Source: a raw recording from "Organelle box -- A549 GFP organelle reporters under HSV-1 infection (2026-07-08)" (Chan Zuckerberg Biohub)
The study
Live A549 human lung adenocarcinoma cells, each well carrying one GFP-tagged organelle marker, are left uninfected or given mCherry-tagged herpes simplex virus 1 (HSV-1) at MOI 3 and imaged on a spinning-disk confocal.

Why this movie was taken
It is one of 32 infected fields (wells B2, C2) filmed with this marker, alongside 18 uninfected fields (A2, D2); it was not chosen for what it shows and may be uneventful. Top left: GFP-TOMM20, mitochondrial outer membrane, a maximum projection that may not span the cells' whole depth. Top right: label-free phase reconstructed from brightfield, one plane. Bottom left: the virus's mCherry, which fills infected cells, one plane. Bottom right: Hoechst (DNA), one plane. Seven frames, at 0, 3, 6, 9, 12, 15 and 18 h after virus was added; cells can move, divide or detach unseen between them. 0.351 µm per pixel. Fluorescence is shown with gamma 0.7 and fixed contrast, and the brightest parts can saturate. Bleaching, drift and focus are not corrected. Fields of one well may overlap and are not independent replicates.

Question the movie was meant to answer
What, if anything, changes in the mitochondrial marker, cell shape, nuclei and viral mCherry signal over 18 h after virus is added, and when?

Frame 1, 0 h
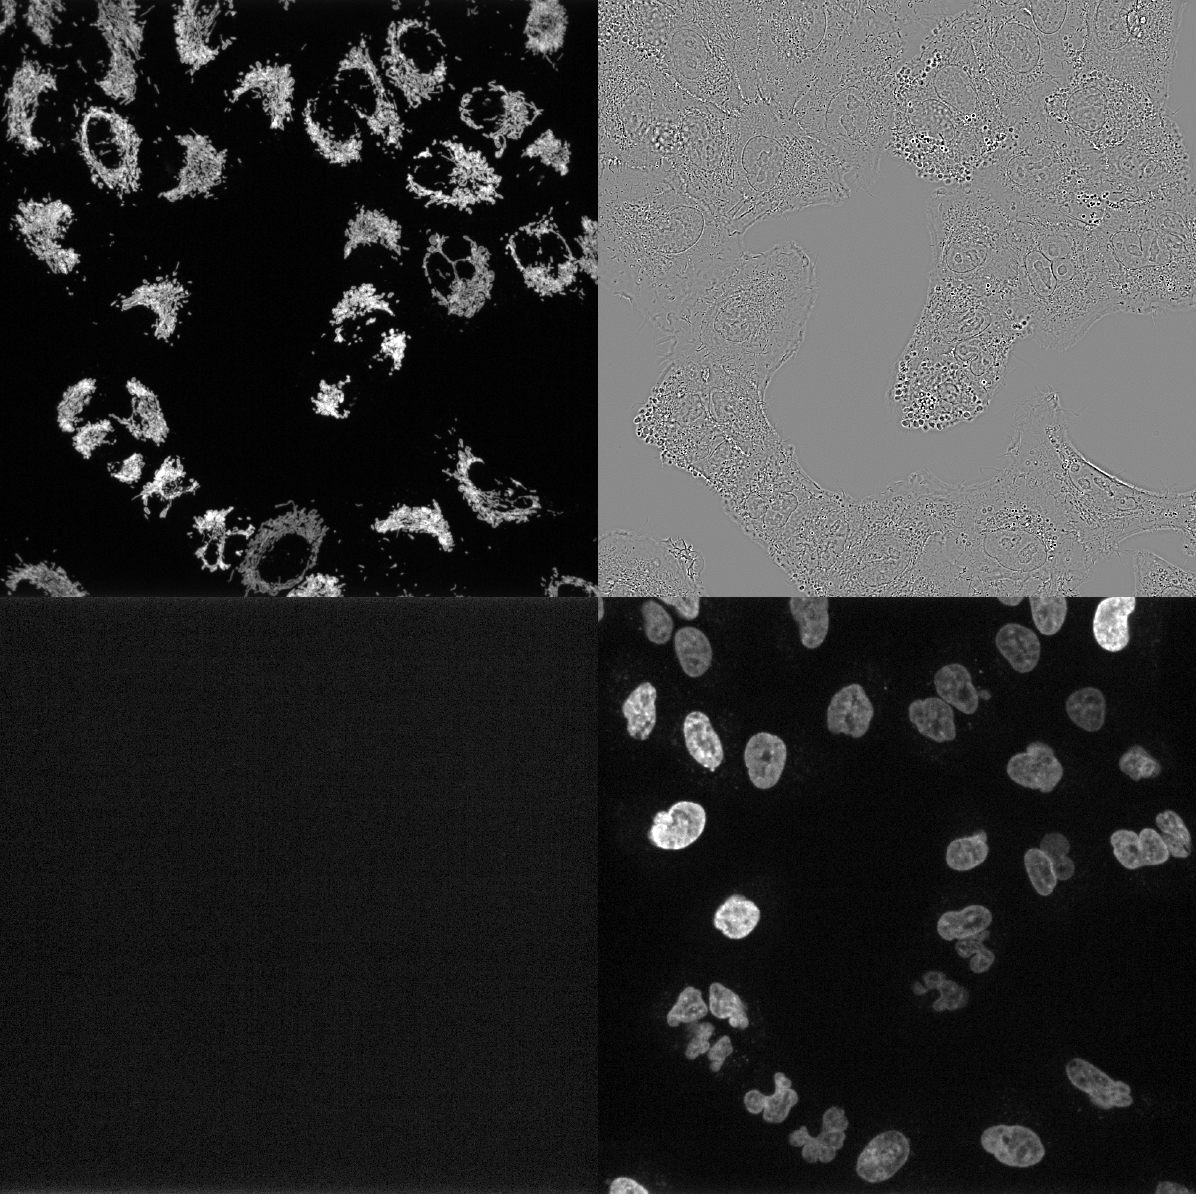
These A549 cells, a lung carcinoma line, are flat epithelial cells at an edge of the monolayer, spread around a cell-free gap with thin lamellae. GFP-TOMM20, a receptor of the outer-membrane import complex, outlines their mitochondria, which normally fuse, divide and travel along microtubules. The experiment asks how HSV-1 disturbs this: in other work, the virus delivers its DNA to the nucleus, expresses genes in a cascade, replicates in nuclear compartments that push host chromatin aside, and reorganises microtubules and organelles within hours.

At 0 h no infection is yet readable. The virus's mCherry is at background everywhere, as expected before viral genes are expressed; particles may already be bound or entering. Mitochondria form dense networks around nuclei or heaped to one side, with short tubules and separate pieces reaching outward, so asymmetry and some fragmentation are baseline features here. Nuclei hold textured chromatin, but several are lobed or in multiple pieces, especially along the lower-left arm of the sheet and beside the gap. This predates viral expression, probably reflecting the cancer line's unstable genome or faulty divisions, and must not later be credited to HSV-1. Some cells also carry many dense round granules, perhaps lipid droplets or lamellar bodies, while remaining well spread.

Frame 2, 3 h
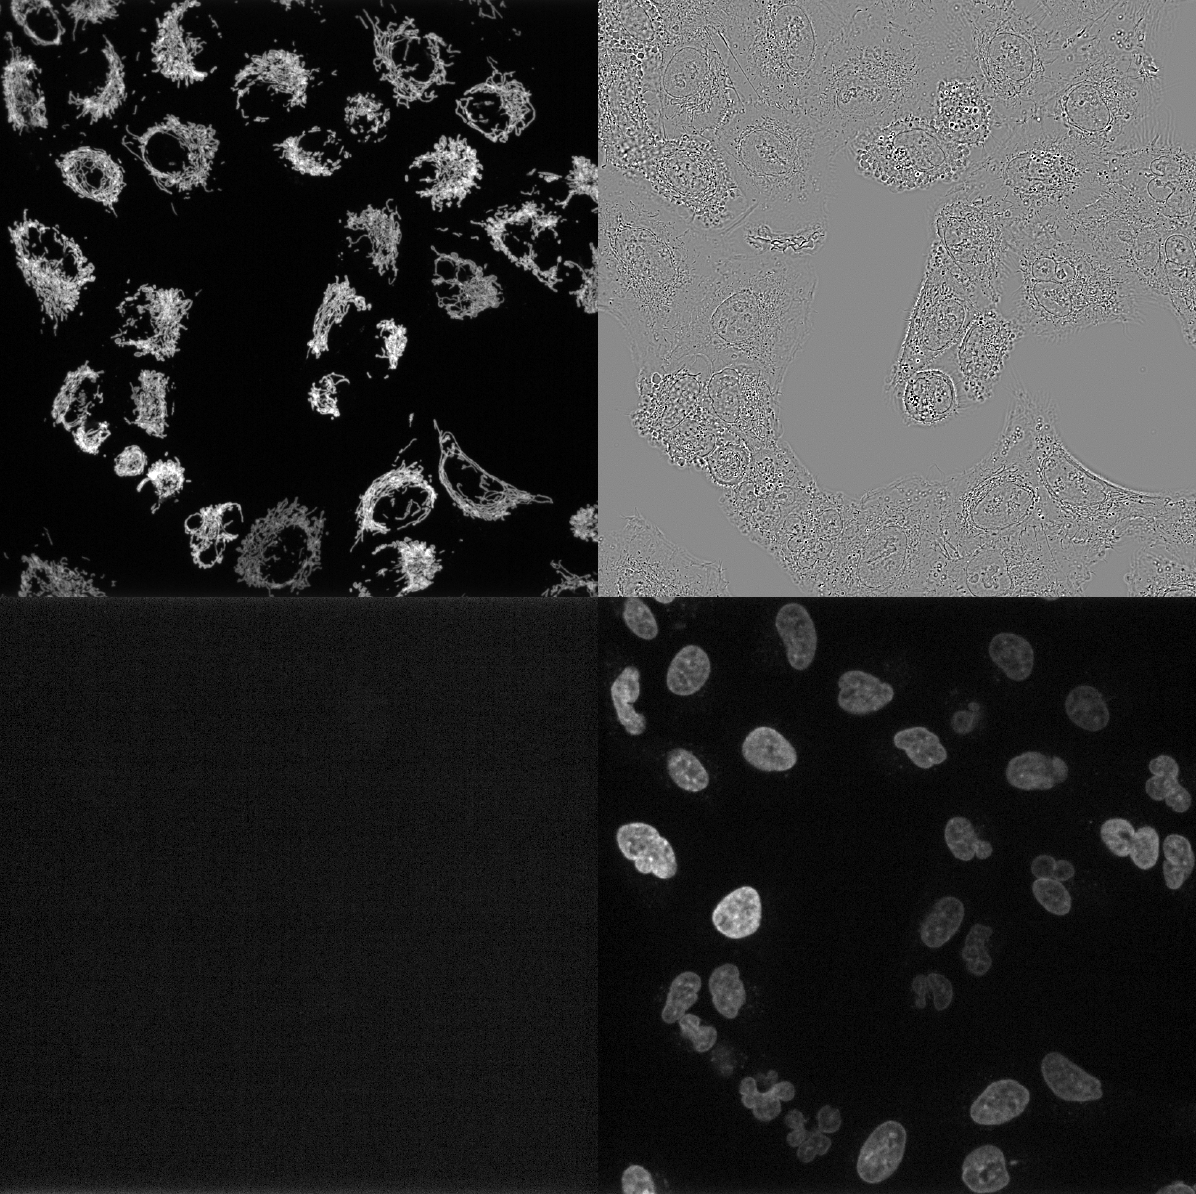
The mitochondria have shifted toward a more fused, extended network across most of the field. At 0 h, GFP-TOMM20 outlined crowded short pieces; now it traces longer tubules that curve around nuclei, most clearly in the two spread cells at the lower right of the gap, and mitochondrial ends per unit length fall by about a fifth. Fusion outpacing division would produce this within hours. Uninfected fields imaged alongside show no such lengthening, which argues against recovery from handling and for a response to the virus or its inoculum, in cells that mostly do not yet express mCherry. In other work, HSV-1-infected cells had more elongated mitochondria by 6 h (PMC9262197).

The first trace of viral expression is just detectable in one cell, a small granular one that has drawn in at the upper side of the gap. A granular cell at the tip of the tongue projecting into the gap and one on the lower-left arm have also drawn in, without clear mCherry. All had lobed or fragmented nuclei beforehand, so pre-existing trouble may contribute. Most neighbours remain spread, and several nuclei look smoother in outline, without the marginated chromatin expected of viral replication compartments.

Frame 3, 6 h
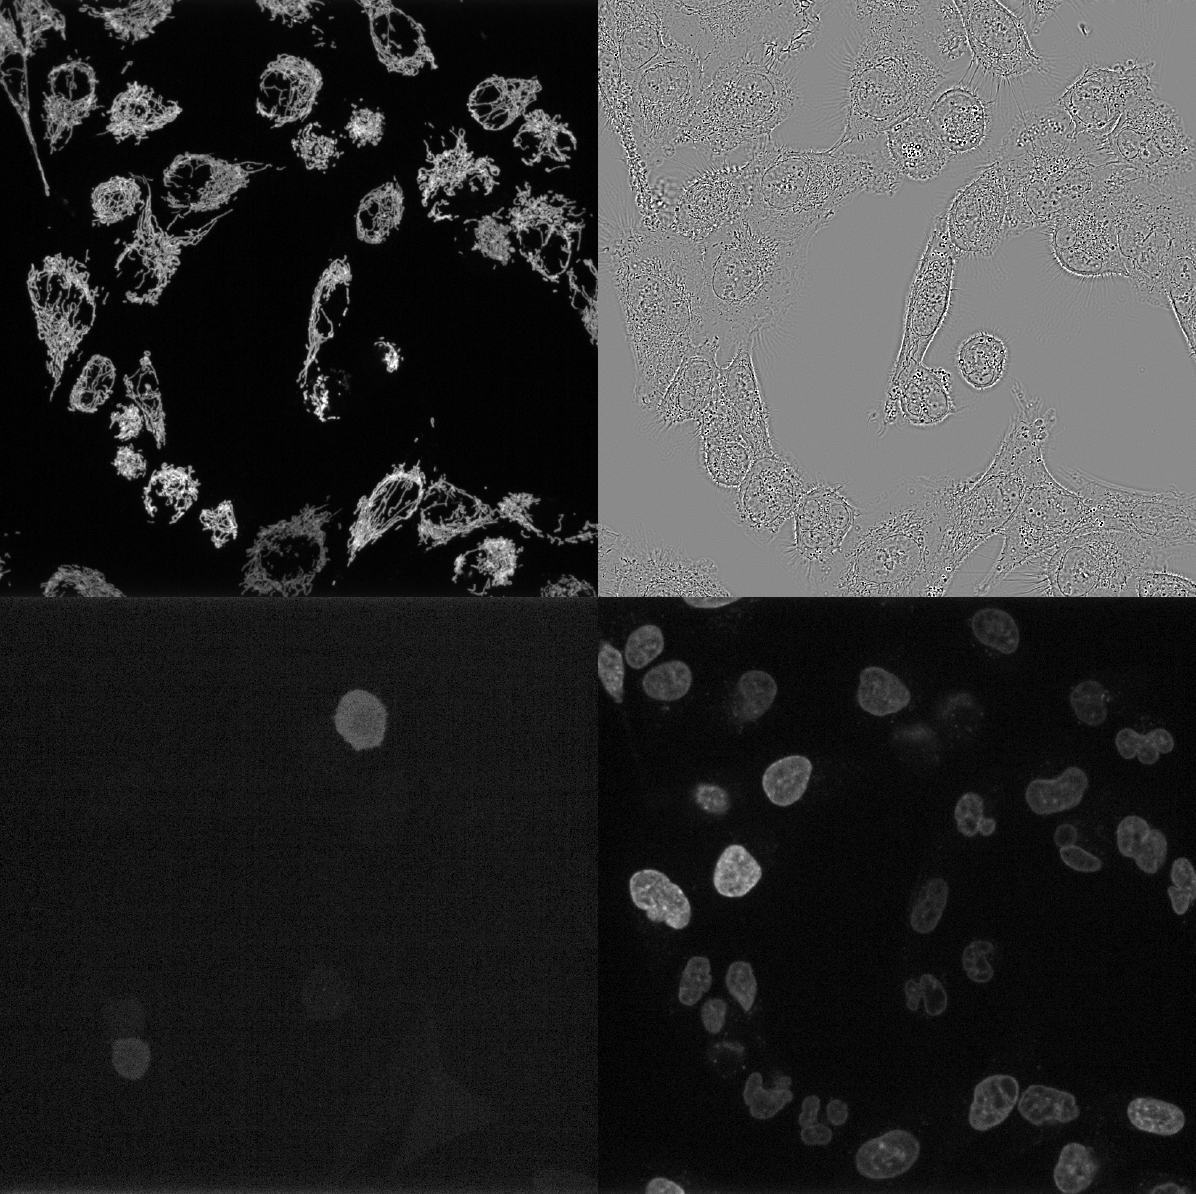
HSV-1 gene expression has now become readable in a few cells: between 3 and 6 h mCherry rose most strongly in the small granular cell on the upper side of the gap that carried the first trace, now fully rounded, and then in a small round cell on the lower-left arm. It is fainter in the latter's neighbour, in the cell at the tongue's tip and in a spread cell below the gap. This uneven start probably reflects differences in virus dose and in each cell's permissiveness.

Mitochondria keep lengthening: spread cells hold long tubules, some aligned along new protrusions, while the brightest cells hold compact, short mitochondria. Uninfected fields still do not lengthen, so this continues to look like a response to the virus or its inoculum.

The drawn-in cells at the tip and on the upper side now express mCherry, making early infection a real contributor. Rounding is not confined to visible expressers: the cell separated from the tongue rounds with clumped mitochondria and no detectable mCherry, and several unlabelled cells contract, leaving retraction fibres, whereas uninfected sheets keep spreading over this interval. The tip cell's nuclear pieces now look rimmed and hollow, perhaps early chromatin displacement, though a single plane cannot confirm it.

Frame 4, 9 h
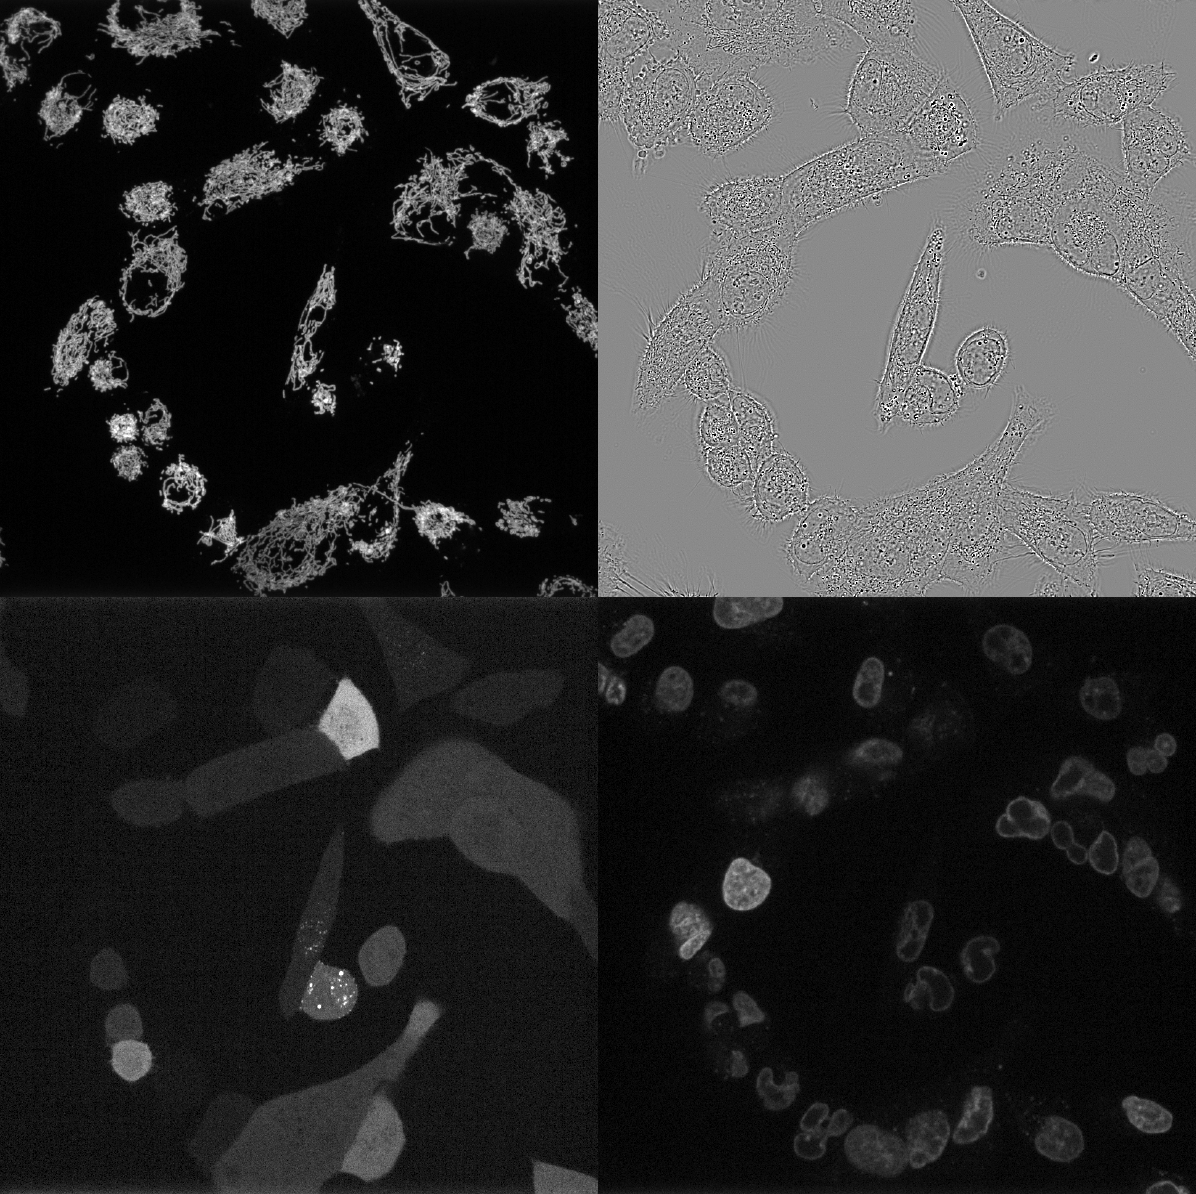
HSV-1 gene expression now spreads through most of the field: between 6 and 9 h mCherry rises in the tongue cells and in many cells around the gap, though several on the left stay at background. Early starters remain among the brightest. The round cell without clear mCherry at 6 h is now positive, so early infection may explain its rounding after all.

Several positive cells' nuclei, especially right of the gap and in the tongue, show chromatin as thin rims around dim interiors, consistent with expanding viral replication compartments, as described in other work (PMC6832731). The two brightest left-hand nuclei, in cells with no detectable mCherry, keep textured chromatin.

To the right and below the gap, nearly even mCherry spans several nuclei, with one slightly brighter cell set off on the right. Above the gap, the second round granular cell of 6 h is no longer separate, and the elongated cell beside it now holds two nuclei in even mCherry. Virus-driven cell fusion is possible; overlap or similar expression could look the same.

Infection has not uniformly fragmented mitochondria: these broad positive areas keep long tubules, while compact networks occur in strongly and weakly labelled cells. The early bright upper cell has re-spread, so its rounding was reversible. Bright mCherry puncta in the tip cell are perhaps viral protein clusters or lysosomal material.

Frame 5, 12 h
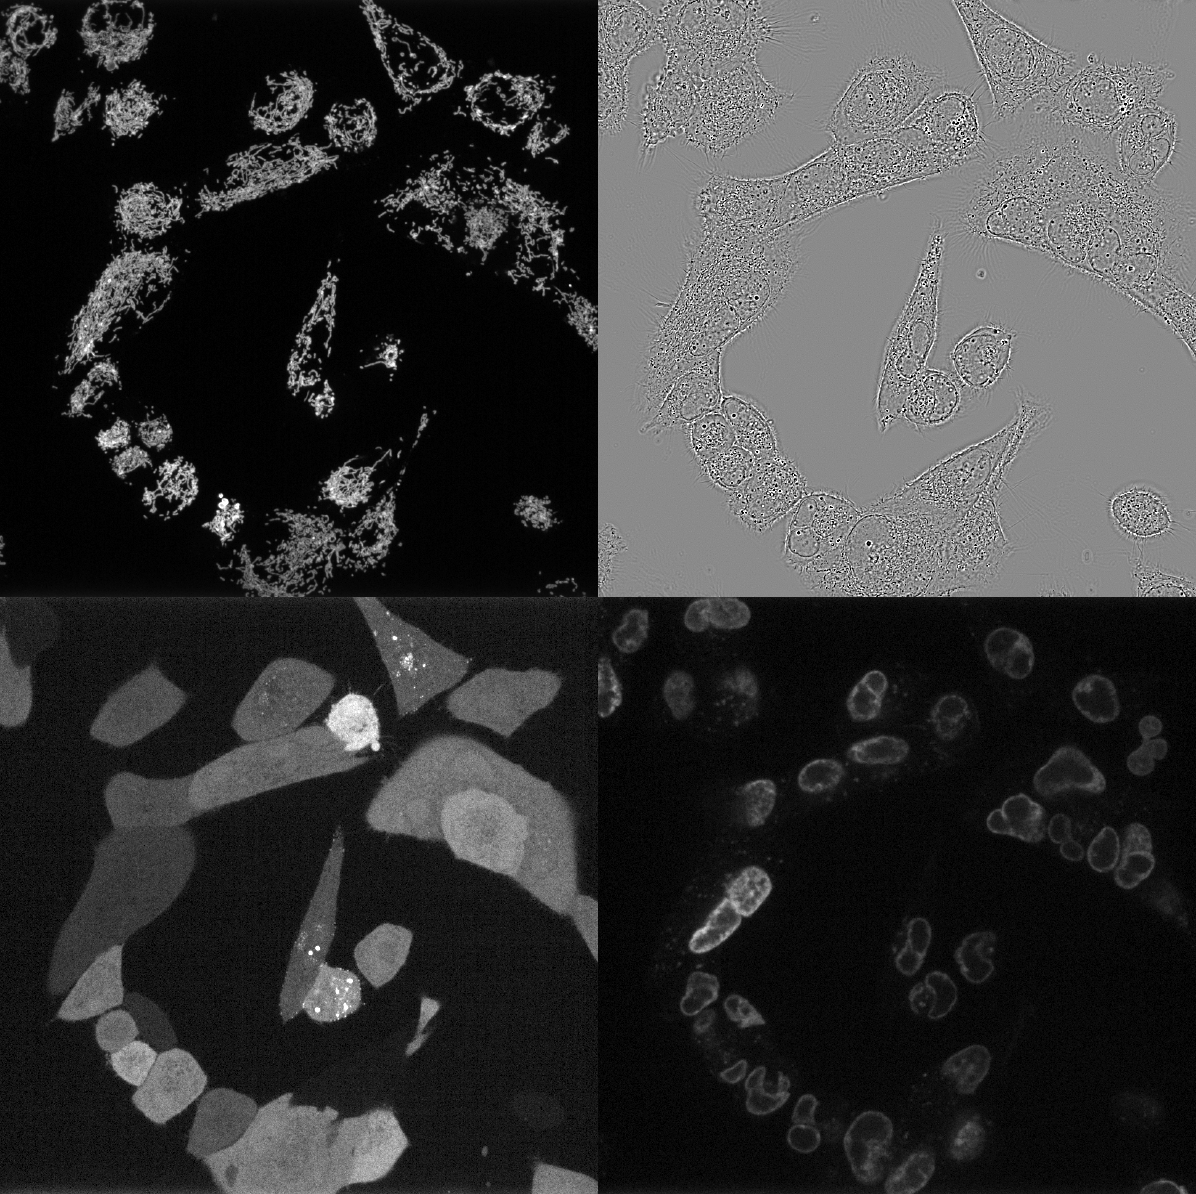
HSV-1 gene expression has advanced through nearly the whole sheet: mCherry rises in most cells between 9 and 12 h, including laggards on the left. More nuclei now show chromatin rims around dim interiors, consistent with expanding replication compartments; even the two bright left-hand nuclei look more marginated.

Mitochondrial division now seems to outpace fusion in the broad positive areas below and right of the gap, where long TOMM20 tubules have become short pieces. Across the field, mitochondrial ends per unit length rise by about a third, back to the 0 h level and no higher than in uninfected fields at this time, so what ends here is the elongated state. Infection stress fits, but is not proven. In one small cell beside the lower area, TOMM20 collects in bright globules, perhaps swollen mitochondria.

A sharp mCherry step outlines a distinct cell within the right-hand area, so that cell at least has not fused. On the left, however, two formerly separate cells now share even mCherry and adjoining nuclei, making fusion plausible there.

The early upper cell rounds again, with a bleb. Below the gap, the bright lower cell still reaches toward the former tip: a thin file of mitochondria links its body to a bright piece there. A weakly labelled neighbour has probably moved in beside it.

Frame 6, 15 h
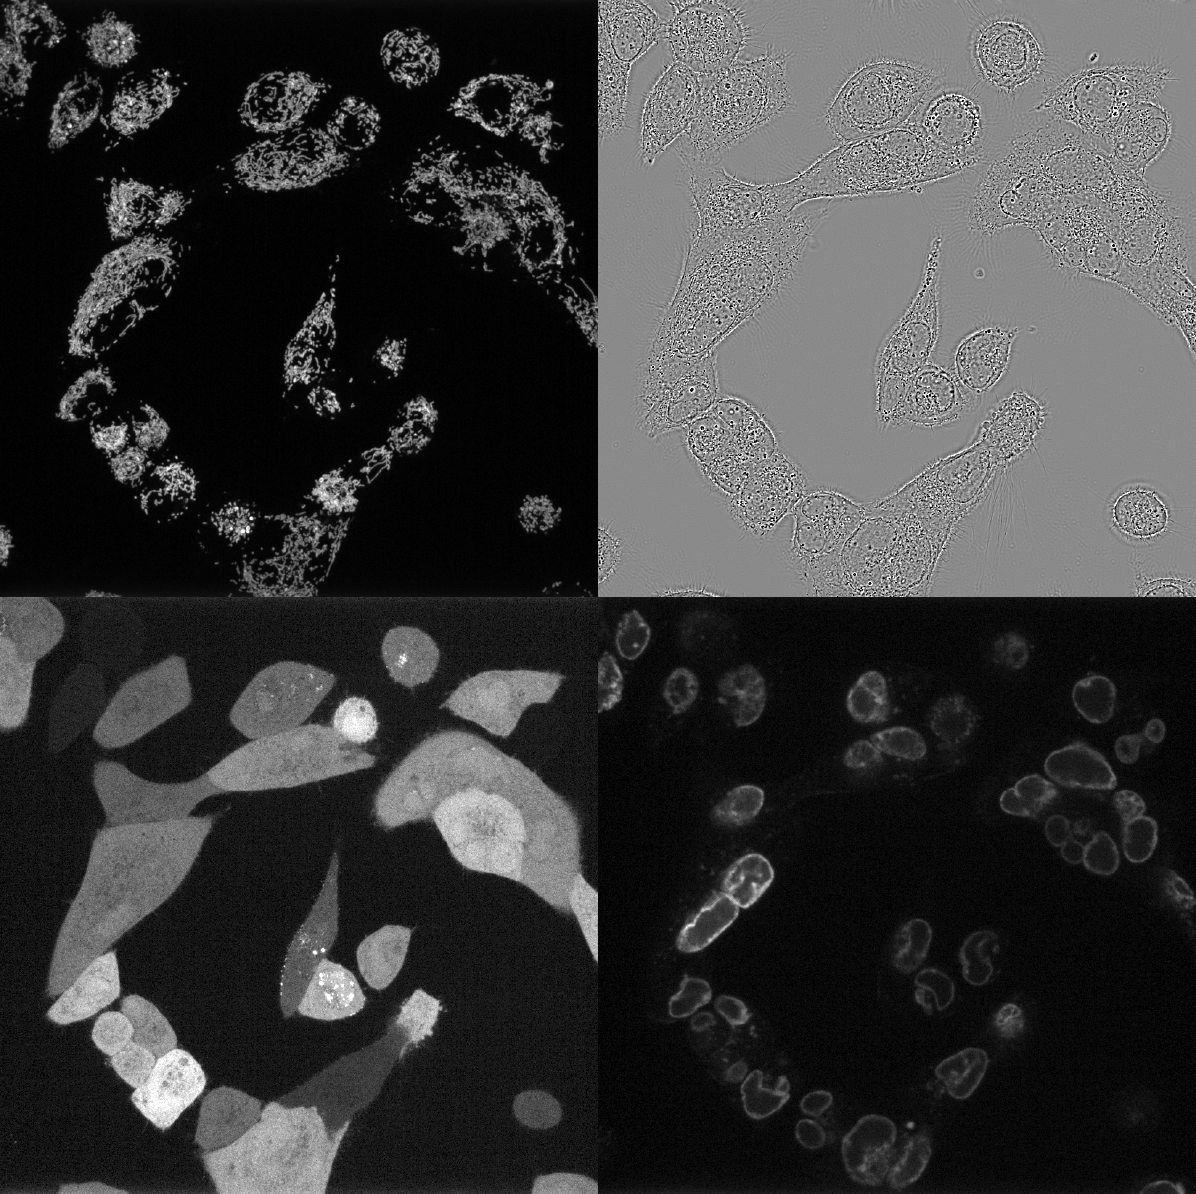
HSV-1 gene expression keeps building, and the late starters are catching up: mCherry climbs in the left-hand cells, the weakly labelled cell below the gap and the isolated round cell, while two cells at the upper left and a rounded one at the upper right show only a trace. In the bright left-hand pair, one nucleus is now a clear rim around a hollow interior, as growing replication compartments would produce. The pair still shares even mCherry, so fusion there remains plausible.

Infected cells are also losing their spread shape, probably as actin and adhesions reorganise. The triangular cell above the gap has rounded up, gathering its mitochondria and mCherry puncta inward, and the upper-left edge cell thins into a neck. TOMM20 stays mostly in short tubules, often packed around nuclei, with no wholesale loss.

At the tip below the gap, a compact bright cell with its own nucleus and mitochondria now sits where there was only a thin process, and the bright lower cell is gone from its former place, so that cell has probably moved its body into its leading end. In the small cell beside the lower area, TOMM20 has broken into scattered round pieces with a few bright globules among them, which still fits fragmentation with some swelling.

